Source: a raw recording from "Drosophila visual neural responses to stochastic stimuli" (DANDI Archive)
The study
The authors altered ion channel expression in single cell types of the fly motion-detection circuit, to ask how input timing affects the speed tuning of motion detection. T4 (light edges) and T5 (dark edges) are direction-selective neurons; the amacrine cell CT1 is one inhibitory input to T4.

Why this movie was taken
It is one of many recordings, from a female fly labelled as a genetic control (CT1 driver, no manipulation). Two-photon imaging (930 nm) in the optic lobe of a living fly; T4 and T5 express GCaMP6f, brighter when calcium rises. Left: fluorescence, fixed contrast. Right: dF/F against each pixel's 25th percentile in this clip, from -29.9% (black) to +529.9% (white). The clip runs 0 to 59.69 s (195 frames, 4 raw frames averaged each), the first 780 of 12762 raw frames; times assume 13 Hz (the series header says 3 Hz). The session included isolated bars, but what was shown during this clip is not stored. Data appear already motion-corrected, so black margins and jumps may occur; horizontal stripes or uniform flicker are probably stray stimulus light. Scale not recorded; no structures are labelled. The clip was not chosen for its content and may be uneventful.

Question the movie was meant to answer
How does calcium in T4 and T5 neurons of a control fly behave over time during a visual-stimulus session?

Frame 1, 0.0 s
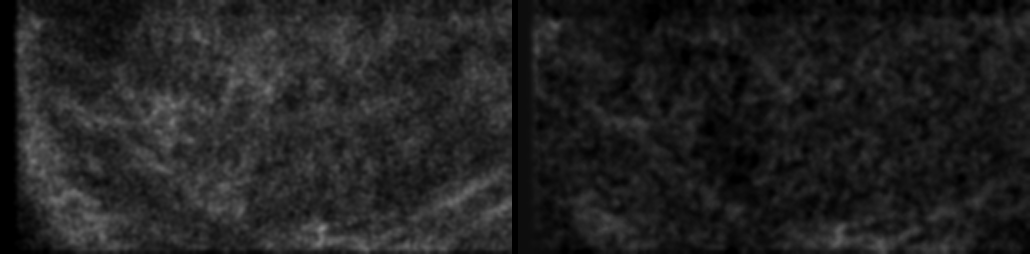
T4 and T5 neurons are resting, or nearly so, in this plane of the living fly's optic lobe. GCaMP6f fluorescence is dim across a mesh of fine processes, and dF/F sits near baseline almost everywhere, including the evenly speckled neuropil in the close-up. Modestly higher calcium shows only in thin strands along one edge of the neuropil, which could be a few active neurites or just noise in a single averaged frame. The fibrous bands are probably bundled T4/T5 neurites or the edge of a terminal layer, but nothing is labelled, so I can't assign them to medulla, lobula or lobula plate.

From other work, T4 dendrites in the medulla compare inputs from neighbouring points in visual space that arrive with different delays, and T5 dendrites do the same in the lobula. Excitation and inhibition, including CT1's onto T4, then favour one direction of motion. Both types send axons to four direction-specific layers of the lobula plate, so a moving edge should raise calcium in a local, retinotopic patch of one layer.

The study asks how input timing sets speed tuning. This control fly has unaltered channels, so it supplies the normal calcium response to compare against. What the fly is seeing now is unknown.

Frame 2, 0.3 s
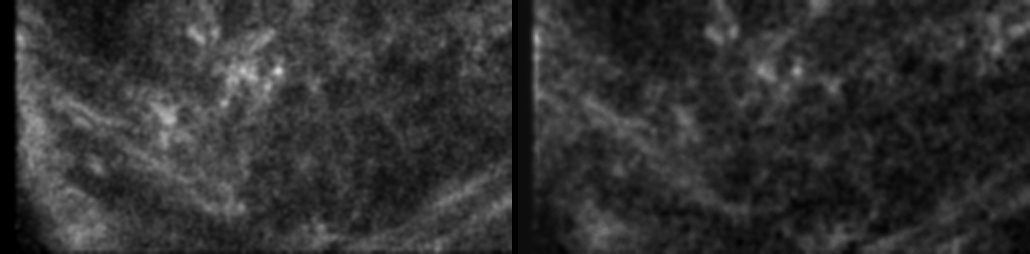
T4/T5 processes across the plane probably raise calcium together within 0.3 s, most strongly in compact spots of the upper neuropil, the oblique neurites on one side and the corner below them. GCaMP6f dF/F roughly doubles in those groups, and over half of the imaged tissue exceeds +50%, where most of it was near +20% a moment ago. GCaMP6f rises fast enough for this. The spots would fit terminals or dendritic branches that receive the strongest input, although the stimulus is unknown.

The broad part of the rise deserves caution. It is about as large in a dark gap that holds few labelled processes as in the quieter neuropil, so out-of-focus fluorescence or stray stimulus light probably adds to it. The spots and oblique neurites gain two to three times more than the gap, which favours real calcium there.

The tissue also moves slightly: the thin strand at the lower edge fades and the empty top margin fills in, which weakens my earlier suggestion that those edge strands were active neurites. No group leads and none follows, so nothing yet resembles a moving-edge response.

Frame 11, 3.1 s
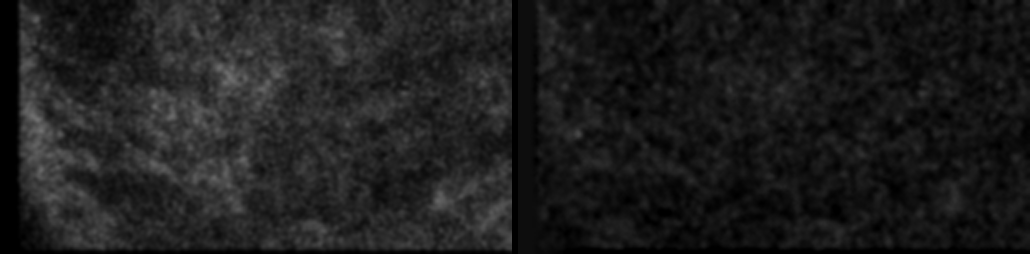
The T4/T5 processes relax toward baseline over about three seconds. The broad GCaMP6f rise falls fastest, halving by 0.9 s. The oblique neurites lose most of their signal by 1.5 s, while the upper spots keep about half of their dF/F at 1.2 s and still stand a little above their surroundings at 2.5 s. A brief calcium rise could end this way: input stops, calcium is pumped out and buffered, and GCaMP6f releases it.

Tissue movement explains part of the flicker on top of this decline. A thin strand near the lower edge shows at 1.8 s but is lost by 2.2 s, and the upper spots nearly vanish at 2.2 s, faintly return at 2.5 s and blur again by 3.1 s, as if processes were slipping in and out of focus. A brain settling after a movement, perhaps the fly's own, would do this. No activity travels across the neuropil, so nothing here marks a moving-edge response.

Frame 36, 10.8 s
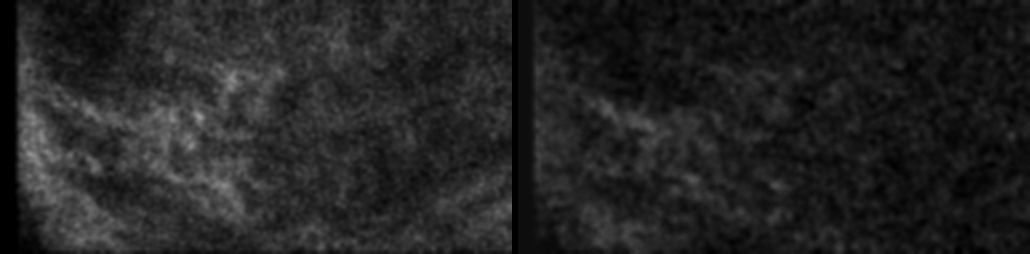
A subset of T4/T5 processes probably has a calcium rise here, after about five seconds of rest. dF/F is nearly flat through 8.3 s, then from about 8.9 s one long oblique neurite, its branched inner end and a process in the upper neuropil gain GCaMP6f signal together, reaching a first peak at 9.5 to 9.8 s. A small spot at the lower edge joins briefly at 9.5 s. By 10.8 s the neurite has fallen to about half and the upper branch has dimmed, while weaker signal occupies neighbouring processes below the neurite. Most of the other neuropil stays near baseline, so the response is local.

These processes brighten where they lie, with no front passing from one to the next, so shared or sustained input fits better than an edge crossing the map at this point. The stimulus is unknown.

The surrounding mesh keeps its layout and position closely, which favours calcium over sideways movement, though a small shift in depth remains possible. The upper processes and oblique neurites that brightened near 0.3 s are involved again.

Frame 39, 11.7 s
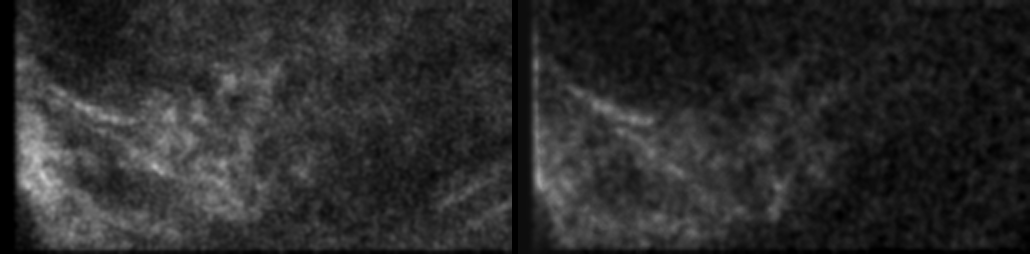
The oblique T4/T5 neurite is driven a second time, and activity then begins to spread from it across the inner neuropil. Its GCaMP6f signal climbs over about 0.6 s from broken patches to a continuous process, strongest at 11.4 s and higher than at 9.5 s, with weak signal around its branched inner end. By 11.7 s it has dimmed a little, while a second strand stands out beneath it, the lower corner rises to about twice its baseline and weak signal reaches the outer border of the inner mesh. The far side stays near baseline.

Fresh synaptic drive to these cells, followed by drive to their neighbours, would produce this order. Processes that appear beside the neurite may make it seem to change course.

Tissue movement is a weaker explanation. The mesh and the strands at the opposite lower edge keep their places almost exactly, and the thin dF/F line at the image margin needs only a tiny frame shift. Depth movement cannot be excluded. This could be the start of ordered spread, but one step cannot establish a moving-edge response.

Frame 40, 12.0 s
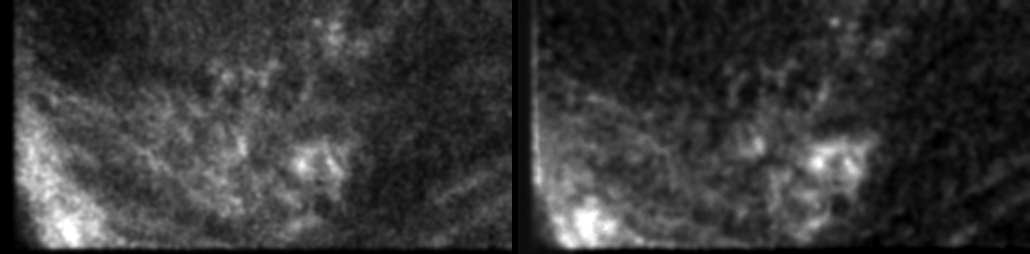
T4/T5 activity probably moves outward from the inner neuropil, as drive reaches the next group of cells. Within 0.3 s, the weak haze at the border of the inner mesh gives way to a cluster just beyond it with several-fold dF/F, as blobs and short strands meshed around dark, roughly round gaps. Those gaps may be unlabelled cells or neurites threading between T4/T5 branches or terminals. The upper spots strengthen with the cluster, and the lower corner roughly triples its dF/F.

GCaMP6f can rise this fast under strong synaptic drive. The oblique neurite weakens and sinks into the signal around it, so its group is already past its peak while others are being recruited.

The whole frame does slip here, but by only about one percent of its width, and the mesh and the far strands slip together and keep their layout. A slip that small cannot carry activity this far, although a change in depth could alter some brightness. This is a second outward step after the one at 11.7 s; further steps with loss behind them would support a moving edge or bar.

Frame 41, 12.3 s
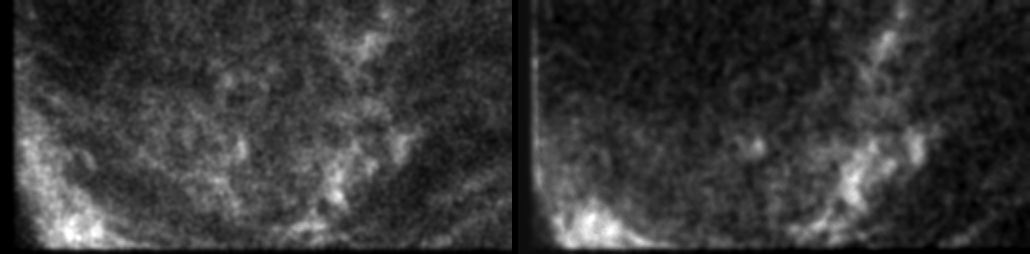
The wave of T4/T5 activity takes another step outward. The compact mesh at 12.0 s has given way to a broken oblique band of high GCaMP6f signal that runs from the lower edge upward, continuing through upper spots that have also stepped outward. The band could be a row of T4/T5 terminals or dendrites at neighbouring points of the retinotopic map, each recruited slightly after the last. A long, narrow front of this kind would suit an elongated bar or edge crossing many cells at once, though the stimulus is unknown.

The brightest blob has largely gone within 0.3 s, fast for GCaMP6f decay alone, so a small shift in depth or position may have helped. Still, the inner mesh keeps its layout and a small spot within it keeps its place, while the band has moved several times farther than the tissue has.

The lower corner behaves differently: it stays strongly active where it lies, as if driven separately or clearing a larger calcium load. The oblique neurite is falling toward baseline behind the front.

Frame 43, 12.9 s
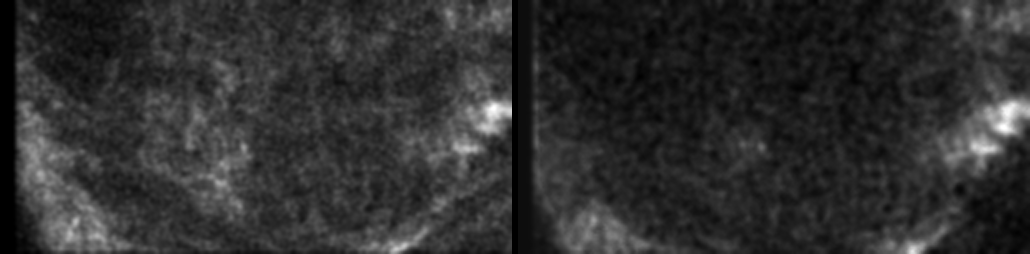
A wave of calcium is probably travelling through neighbouring T4/T5 processes, each group active briefly as drive passes to the next. The peak GCaMP6f signal leaves the inner part of the oblique band, passes through a small cluster at 12.6 s, and reaches a stronger group at the outermost neuropil by 12.9 s, crossing a little over a third of the imaged width per second. The upper patches step outward in parallel. Behind the front, the band fades to a dim haze and then near baseline, while the lower corner dims in place and a strand along the opposite lower edge brightens.

The inner mesh barely moves, so a whole-tissue slide cannot explain this. A moving transient fits well, with sub-second decay plausible for GCaMP6f, though some depth shift remains possible.

A bar or edge crossing the retinotopic map would produce such a sequence, but the stimulus is unknown and one sweep cannot show direction selectivity.

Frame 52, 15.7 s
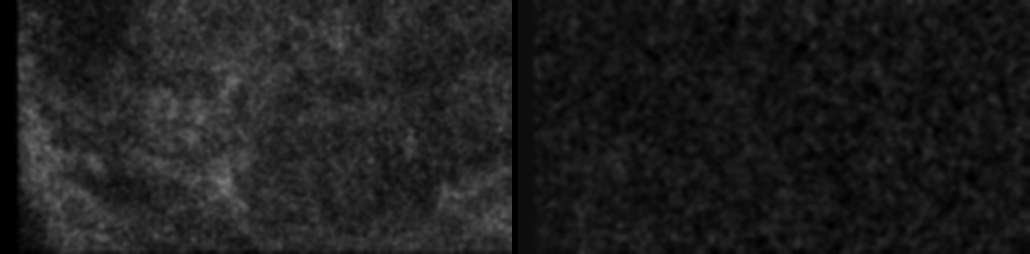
The T4/T5 processes return to rest as the travelling activity leaves the imaged area. The front reaches the outer margin at 13.2 s and is mostly gone by 13.5 s, leaving a haze and a thin strand there that fade by 13.8 s. The wave may continue in cells outside the view.

The lower corner instead fades in place, dropping by about two thirds every 1.2 s or so; it is still weakly raised at 14.8 s and close to baseline by 15.7 s. That smooth loss in a stable spot is what calcium clearance and GCaMP6f unbinding should produce, and the branching inner mesh holds its position meanwhile, so real calcium activity gains support there.

The outer group's collapse is faster, though still possible for GCaMP6f if drive stopped abruptly. Strands along the neighbouring lower edge change layout as it fades, so a local depth shift may have contributed.

From about 15 s dF/F is nearly flat everywhere, suggesting these neurons have little ongoing activity between brief episodes. Whether a stimulus ended is unknown.

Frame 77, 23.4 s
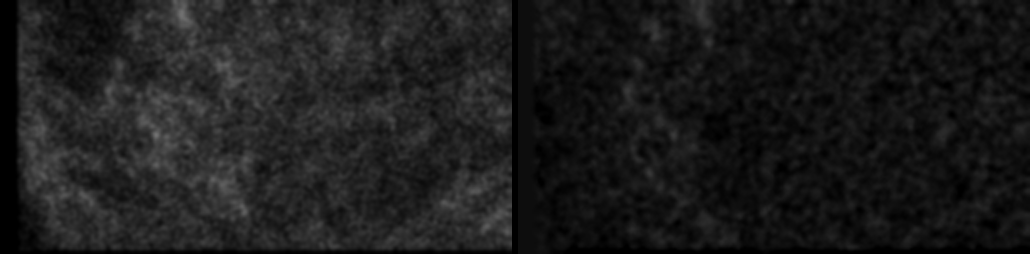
The T4/T5 neurons stay at rest for about seven more seconds, then a weak group probably begins to raise its calcium. dF/F is flat through 22.8 s, so the quiet after the last episode persists and supports low ongoing activity in these cells.

At 23.1 s a short, faint streak of GCaMP6f signal appears at the inner edge of the neuropil. By 23.4 s it has been replaced by signal in an upper process and a loose chain of spots curving down through the inner neuropil, slightly farther outward. A chain of neighbouring processes could be retinotopically adjacent cells receiving a common input, like the narrow band in the outward sweep at 12.3 s, though here the rise is many times weaker.

The branching mesh changes texture and its previously bright junction dims, so a small depth shift may contribute. One faint step outward cannot establish direction; further progression beyond the chain would favour stimulus-driven activity.

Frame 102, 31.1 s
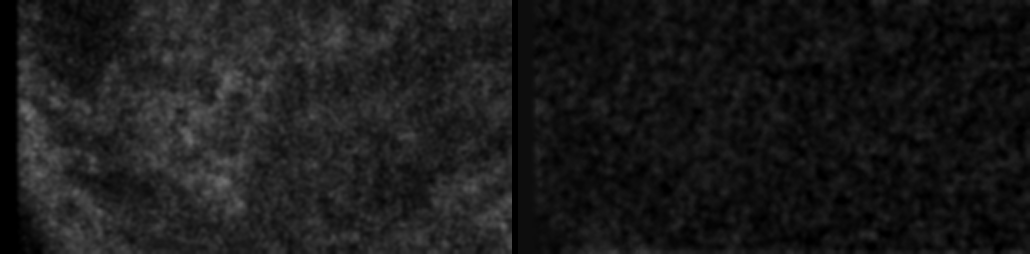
A second calcium wave probably sweeps outward through the T4/T5 processes, weaker than the first, and two local rises follow it. After the chain at 23.4 s fades, a cluster beyond the inner mesh carries the GCaMP6f peak at 24.0 s. The peak then passes outward through successive groups and reaches the outer margin by 25.2 s, with each group dimming behind it. Its speed, a little over a third of the imaged width per second, matches the sweep near 12.6 s, but its peak dF/F is less than half as high. The mesh moves by at most about one percent of the image width, so the wave is not a tissue slide. A bar or edge driving these cells less strongly would fit, though the stimulus is unknown.

The forked neurite at the lower edge sharpens as the wave leaves, brightens at its tip near 27.1 s, then dims through 29.8 s; a small focus change may contribute. The opposite lower corner rises alone, peaks near 28.6 to 28.9 s and is close to baseline by 31.1 s. Its slow rise and fall in place suggest separate, longer input or slower calcium handling.

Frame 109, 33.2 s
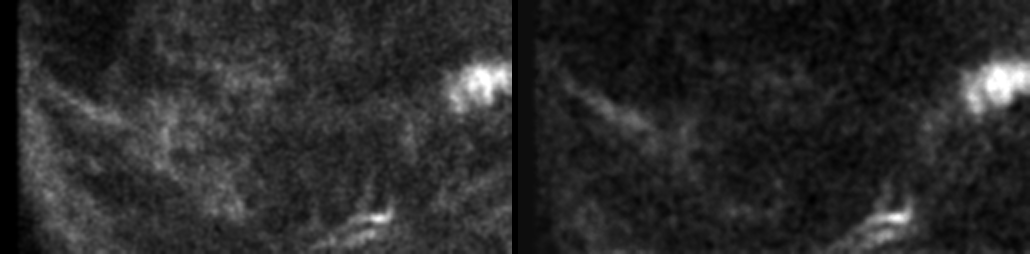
The T4/T5 processes are firing up again after about 1.5 s of rest, with calcium rising almost together at three separate sites. A trace of GCaMP6f signal at the outer margin at 32.6 s becomes a strong cluster by 32.9 s. By 33.2 s the cluster has enlarged and its front has spread inward, with weak signal ahead of it. A forked neurite at the lower edge and the oblique neurite on the opposite side start faintly at 32.9 s, then strengthen in place.

Near-simultaneous onset at distant sites suggests a shared event. A visual stimulus driving T4/T5 processes in more than one layer or neuropil would do this, with the cluster's lobes probably being neighbouring terminals or dendrites. Brain movement is the other shared cause: the mesh changes somewhat and the outer lower strands soften. However, the mesh largely stays put, and the gains far exceed the losses, so calcium fits better.

Inward spread, unlike the outward sweep near 12.9 s, could reflect a differently moving stimulus, but two frames cannot show that.

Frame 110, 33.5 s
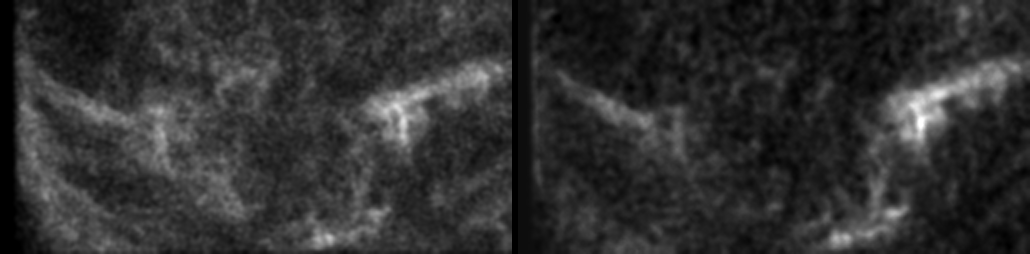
A calcium wave is probably sweeping inward through neighbouring T4/T5 processes. The outer cluster that peaked at 33.2 s has dimmed to a moderate GCaMP6f trail, while the peak now sits farther in, at a branched process near where only weak signal lay ahead of the front. The lower forked neurite changes in parallel: its tip dims, its inner end brightens, and a thin active strand now runs from it toward the main band. A bar or edge crossing the retinotopic map could drive both fronts together, and the trail fits calcium clearing after drive has passed on.

A third consecutive inward step strengthens the progression suggested at 33.2 s, opposite to the sweep near 12.9 s. Lobes along one side of the band may be dendrites or terminals bordering a layer.

The oblique neurite stays active nearly in place. The frame does shift slightly, but far less than the front advances. Some refocusing remains possible, and the stimulus is unknown, so direction selectivity cannot be judged.

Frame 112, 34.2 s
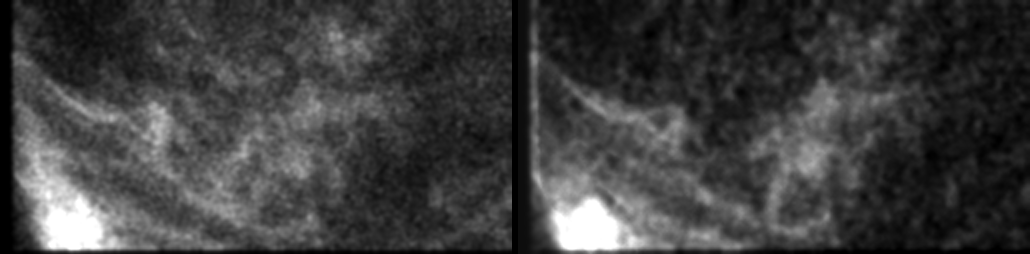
The inward calcium wave in the T4/T5 processes keeps going but weakens and broadens, while a separate, much stronger rise begins in the opposite lower corner. At 33.8 s the GCaMP6f peak lies slightly farther in than at 33.5 s, and the outer trail has nearly cleared. By 34.2 s diffuse signal fills the inner neuropil and the lower fork has retreated inward into a faint loop. Five inward steps, with loss behind the front, support successive recruitment of neighbouring cells. The spread could mean weaker, less synchronous drive, or defocus.

The corner rises from near baseline at 33.5 s to beyond the dF/F scale by 34.2 s. It starts while the tissue between is still quiet, so the wave did not simply reach it; another T4/T5 group is probably driven at a different moment. The haze around it may be scattered light. The oblique neurite sharpens and the margin shifts, so some tissue movement contributes, and a bright structure entering the plane remains possible. Slow fading in place would favour calcium, as at 14.8 s.

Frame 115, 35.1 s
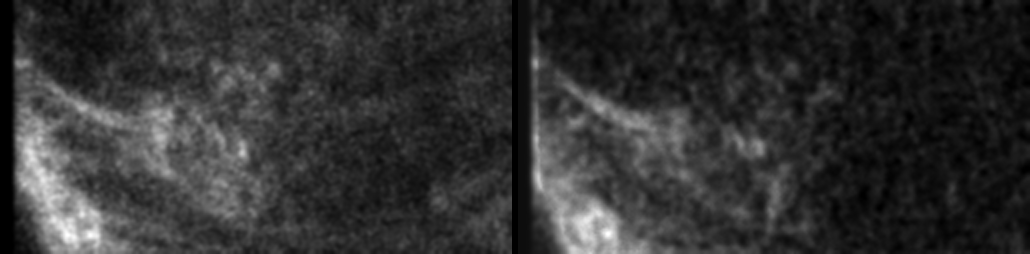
The inward calcium wave in the T4/T5 processes ends, and the strongly driven corner group begins to recover. At 34.5 s the diffuse GCaMP6f signal gives way to a compact spot slightly farther in. That spot stays nearly in place and fades through 35.1 s, so recruitment has probably stopped, with calcium clearing from the last processes reached. The lower loop also dims where it lies. The mesh sharpens at 34.5 s, so defocus probably caused part of the broadening at 34.2 s.

The corner activity spreads along the adjacent margin at 34.5 s, then declines over about 0.6 s without moving away, though it is still well above baseline at 35.1 s. This passes the test set at 34.2 s and favours calcium over a bright structure merely entering the plane. Drive to this group has probably weakened or stopped, leaving calcium pumping and GCaMP6f unbinding to set the fall.

The oblique neurite remains active while its neighbours fade, perhaps from longer input or slower clearance. The stimulus is still unknown.

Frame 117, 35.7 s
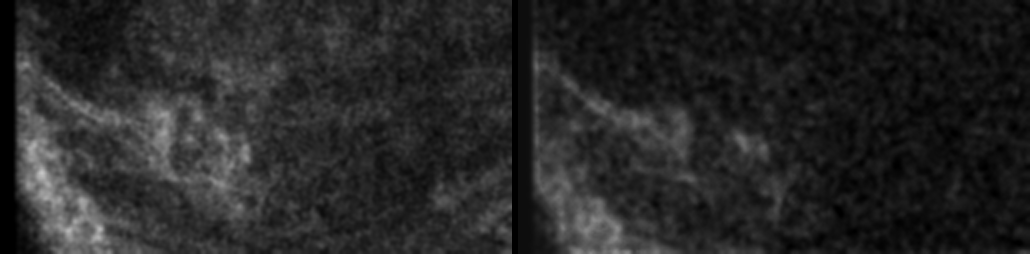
The T4/T5 processes are recovering together, with no new group recruited. The corner group keeps fading where it lies, from strong dF/F at 35.1 s to a weak haze at 35.7 s. As its glow falls, it resolves into a ring around a dark centre, possibly processes surrounding an unlabelled cell or neurite. A decline over more than a second from the 34.2 s peak, without outward movement, strengthens the case for calcium clearance and GCaMP6f unbinding after drive has ended.

The oblique neurite holds its signal through 35.4 s, then loses much of it by 35.7 s, so it outlasts its neighbours only briefly. The compact inner spot, which I described as fading by 35.1 s, sharpens into two lobes at 35.4 s and is still weakly visible now. The surrounding mesh sharpens and softens with it, so a small depth shift probably caused that rebound and some of the last dimming, rather than renewed input.

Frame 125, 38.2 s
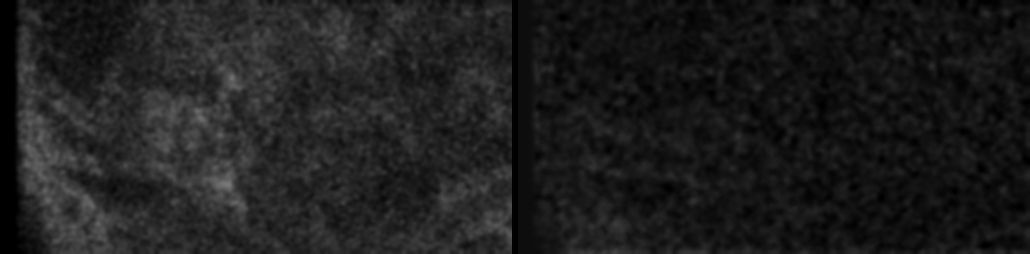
The T4/T5 processes complete their recovery and return to rest, with no new group recruited. The corner group loses GCaMP6f signal in place and falls to about a tenth of its peak by 37.8 s, about 3.5 s after 34.2 s. The loss is fastest at first, with a time constant near 1.1 s, and then slows to about 1.6 s. GCaMP6f unbinding alone should be quicker, so the tail probably reflects slow calcium clearance after a large load, or weak leftover drive.

The oblique neurite and the inner spot fade gradually over the same seconds, still faint at 36.6 to 36.9 s and near baseline by about 38 s. All three groups therefore recover together, which fits drive ending in each at about the same time. The neurite's course changes slightly as it fades, so a small tissue shift probably contributes.

The corner ring remains visible in raw fluorescence at 37.2 s with little dF/F. It is therefore probably standing anatomy: processes around an unlabelled structure, or perhaps a cell body whose nucleus excludes GCaMP6f.

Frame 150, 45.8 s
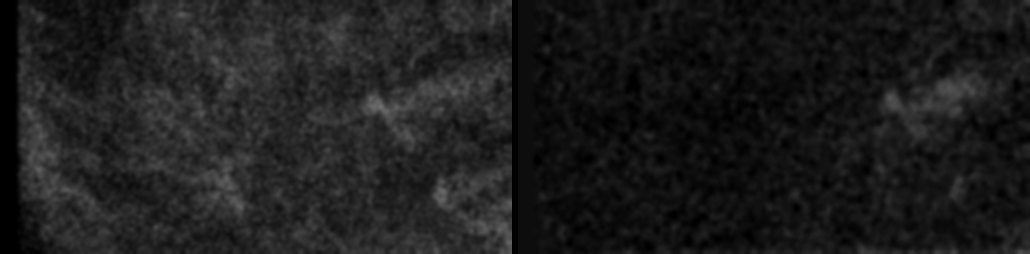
The T4/T5 processes stay at rest for roughly another six seconds, then activity enters at the outer margin and probably begins to travel inward. dF/F is flat from about 39 s through 44.9 s, so the rest between episodes still looks nearly silent. The thin dF/F line at the image margin shows that the frame shifts slightly during this rest without creating false activity inside the neuropil.

At 45.2 s GCaMP6f signal appears in a small spot at the outermost neuropil. At 45.5 s it occupies a band extending inward from that margin, and by 45.8 s the peak lies still farther in, in a forked process with a compact spot at its junction. The order and path resemble the start of the inward wave near 33 s, at roughly a third of its strength. Neighbouring cells recruited in turn by a bar or edge would do this, though the stimulus is unknown.

The oblique neurite and opposite corner stay at baseline, unlike at 33.2 s, so this event is more restricted. The lower-edge fork sharpens, but the mesh keeps its layout, which favours calcium over processes entering focus.

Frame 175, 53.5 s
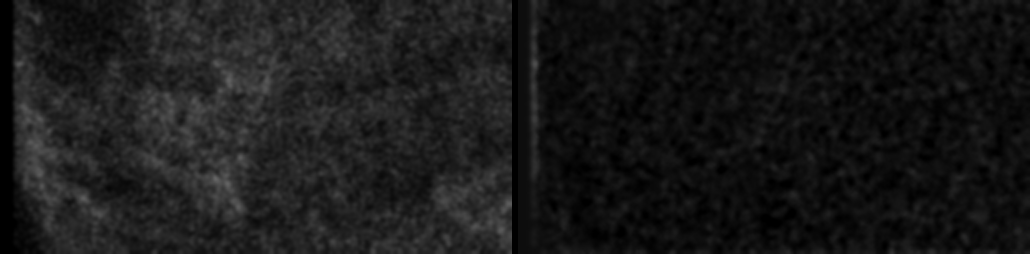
The inward wave crosses the middle of the neuropil and the T4/T5 processes then return to rest. The GCaMP6f peak moves from the forked process at 45.8 s to a compact patch farther in at 46.2 s, steps inward again at 46.5 s, and fades near the border of the inner mesh at 46.8 s. Faint streaks beyond it, in the inner neuropil, last until about 47.7 s and may be the wave's weak continuation. Each group dims as the next brightens, and the mesh moves by less than one percent of the image width, so successive recruitment fits and a tissue slide does not. The speed, about a third of the imaged width per second, matches the earlier sweeps, as a stimulus moving at one set speed would produce.

The tip of the lower fork behaves differently: it glows weakly on and off through 51.1 s, mostly when the fork looks sharp, so refocusing probably explains much of it.

dF/F otherwise stays flat from 48 s through 53.5 s, again suggesting little ongoing activity between episodes. The mesh texture shifts and the fork blurs by 53.5 s without strong false activity, so modest movement alone need not produce the large signals seen earlier.

